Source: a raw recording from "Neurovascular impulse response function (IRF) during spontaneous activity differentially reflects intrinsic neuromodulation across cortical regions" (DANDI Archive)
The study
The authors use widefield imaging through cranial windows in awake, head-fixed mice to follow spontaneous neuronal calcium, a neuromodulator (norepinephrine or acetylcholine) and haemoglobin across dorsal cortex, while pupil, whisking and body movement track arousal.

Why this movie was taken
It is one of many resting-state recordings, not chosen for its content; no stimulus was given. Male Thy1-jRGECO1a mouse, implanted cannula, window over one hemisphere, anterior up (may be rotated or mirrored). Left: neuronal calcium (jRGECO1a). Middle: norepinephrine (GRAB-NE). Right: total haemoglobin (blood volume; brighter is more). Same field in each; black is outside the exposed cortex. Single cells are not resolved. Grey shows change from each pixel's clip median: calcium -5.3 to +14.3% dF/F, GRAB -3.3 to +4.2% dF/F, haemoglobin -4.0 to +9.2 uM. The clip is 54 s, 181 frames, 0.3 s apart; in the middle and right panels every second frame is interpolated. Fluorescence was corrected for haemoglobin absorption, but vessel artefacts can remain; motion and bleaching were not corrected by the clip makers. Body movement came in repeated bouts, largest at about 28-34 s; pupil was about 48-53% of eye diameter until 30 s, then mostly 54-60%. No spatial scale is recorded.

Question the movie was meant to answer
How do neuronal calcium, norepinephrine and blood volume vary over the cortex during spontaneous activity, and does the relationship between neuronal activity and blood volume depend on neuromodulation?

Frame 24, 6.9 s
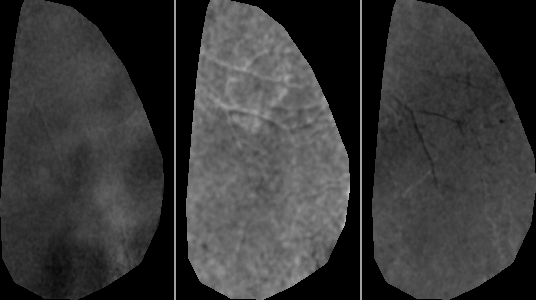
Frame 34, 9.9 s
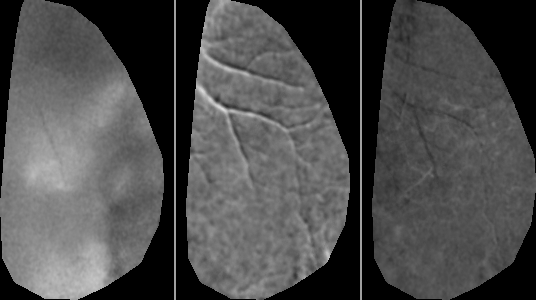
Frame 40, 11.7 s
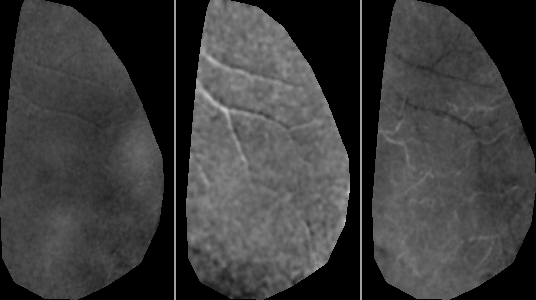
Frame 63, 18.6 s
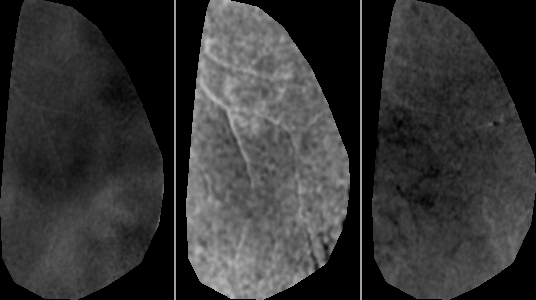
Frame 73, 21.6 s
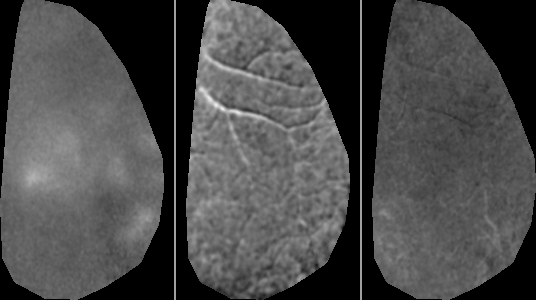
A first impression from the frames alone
Two presumed venous territories trade blood-volume state across the large bout and stay switched for about 20 s. Seen: before the bout the central trunk is usually low (3.0, 6.0, 16.8, 19.8, 24.6, 28.8 s), while the posterolateral vessels are often raised (3.0, 15.3, 16.8, 18.3, 23.1, 26.1, 27.6 s). From about 32 s the central trunk is raised almost continuously to 50.7 s, even at 49.2 s when surrounding tissue is depleted. The posterolateral vessels are mostly depleted from 29.4 s to 54.0 s. Exceptions are 0.0, 6.0 and 28.8 s, when the lateral trunk is also low, and 49.2 s, when it briefly recovers. GRAB-NE streaks over the posterolateral vessels flip from mostly dark to mostly bright, as absorption predicts. Known: pial veins fill and empty more slowly than arterioles. Inference: the bout may have moved stored blood between drainage routes, or one vein was compressed or emptied as the other expanded. This slow redistribution far outlasts the neuronal activity and would bias any coupling estimate that treats haemoglobin as memoryless.

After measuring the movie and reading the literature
Brain veins shifted oppositely after one movement bout
After one large movement, a vein in the middle of a mouse's cortex stayed fuller for about 20 seconds, as expected where blood volume stayed high, while veins towards the back and side became less full; this was seen once, and nothing shows blood moving from one to the other.

First, what is missing or negative. There is one large bout in one mouse. No second such bout, flow or diameter was available, no other clip repeats the pattern strictly (0 of 5), and the lateral trunk's step is not significant against a conservative surrogate test (p=0.06-0.20).

The opposite change is nevertheless in the pixels. Across full vessel width, relative to flanking tissue, the central trunk goes from -0.28 to +0.74 uM and the lower posterolateral trunk from +0.20 to -0.47. Because those regions were drawn on the step map, I redrew them from vessel edges in another movie: +1.05 and -0.73. The steps survive motion regression and removal of the largest motion artefact, and form a component apart from motion.

The story attached is too strong. The lateral trunk rises with the bout, then sinks from about 34 s; its best breakpoint is 35 s against 30 s for the central trunk, though a tributary and a posteromedial vein do step at 29-30 s relative to tissue. Within each epoch the two trunks are uncorrelated or positively correlated, up to +0.50, so they do not trade moment to moment. GRAB streaks oppose haemoglobin over the tributary but follow it over the central trunk, so they are not uniform support.

The central trunk needs no new mechanism. Its tissue stays hyperaemic, and a fit made only before the bout predicts most of its later level. Slow filling of pial veins during running is in print (PMC4181491).

The lateral trunk is the open part. Its tissue drops below baseline at 34-40 s while calcium and GRAB-NE are still somewhat raised, compatible with norepinephrine-linked constriction, the source study's theme, but untested. Tissue history predicts the vein should be raised, not lowered. Compression near the window edge and slow drift, cut into a step by the 54-s excerpt, remain possible. One connected vessel gains above and loses below, which invites a drainage reading, but nothing measured shows transfer.

Other mice divide: a mutant-sensor mouse shows opposite vein changes with different timing, in hand-picked and unstable vessels; another aroused mouse shows only central-territory veins rising. The nearest paper, PMC11931294, reports early opposite haemoglobin changes in veins around locomotion. What is left as new is a single late, lasting offset. The source paper could not be found. I rate this a one-event variant of known vein behaviour.

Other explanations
For the lateral trunk:
1. Compression or shift at the posterolateral window edge, about 25%. For: strongest near the edge; both fluorescences brighten there (tributary GRAB -0.05 to +0.83%; tributary calcium 0.22 to 0.86); displacement proxies shift slightly (central -0.31 to +0.45). Against: the step survives motion regression and width integration, no focus-like side lobes. Compression with little image shift is not excluded.
2. Slow drift unrelated to the bout, about 15%. For: phase-surrogate p=0.06-0.20, breakpoint 35-36 s rather than 30 s, trunk already filling +0.14 uM per 10 s before. Against: tributary and posteromedial vein step at 29-30 s.
3. Blood diverted between drainage routes (first reader), about 7%. For: opposite signs along one continuous vessel. Against: no moment-to-moment anticorrelation, different onset and course, one event, flow unmeasured.
4. Pure image artefact, about 8%: motion, focus and saturation (at most 8% of pixels at 30-34 s) checked and insufficient.

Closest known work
PMC11931294 (opened in passages): nearest. 2343 locomotion events, 40 mice; large draining veins lose HbT early while arteries and veins in the whisker region gain it; meningeal veins did not exceed baseline during the rest of the response. Same: opposite vein HbT around movement. Different: an early dip; here the lateral trunk first rises with the bout and is low later, from about 34 s. Left as new: only the late, lasting offset in one trunk, seen once.
PMC4181491 (opened): in running mice pial arteries dilate fast, pial veins slowly, most dural vessels constrict. Same: slow vein filling, opposite vessel classes. Different: two-photon diameters, no territories. Whether any trunk here is dural is unknown.
PMC11177117 (opened in passages): method only.

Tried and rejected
Rejected: ROI selection as sole cause; large-motion frames, motion, focus, saturation as sole cause; continuous exchange between trunks; tissue memory for the lateral trunk. Tried and negative: repeat in the same mouse, in rec_16137899. Even-numbered frames are interpolated; surrogate tests used only real frames. Projection and excerpting: clip-median subtraction shifts each pixel by a constant and cannot make a step, but sets the sign, so 'raised' and 'depleted' are relative to this 54-s excerpt of 600 s. Excerpting could turn slow drift into an apparent step; that is open. Widefield pixels over a vein mix vein and tissue, hence flank subtraction. Venous identity was judged from shape and slowness only.

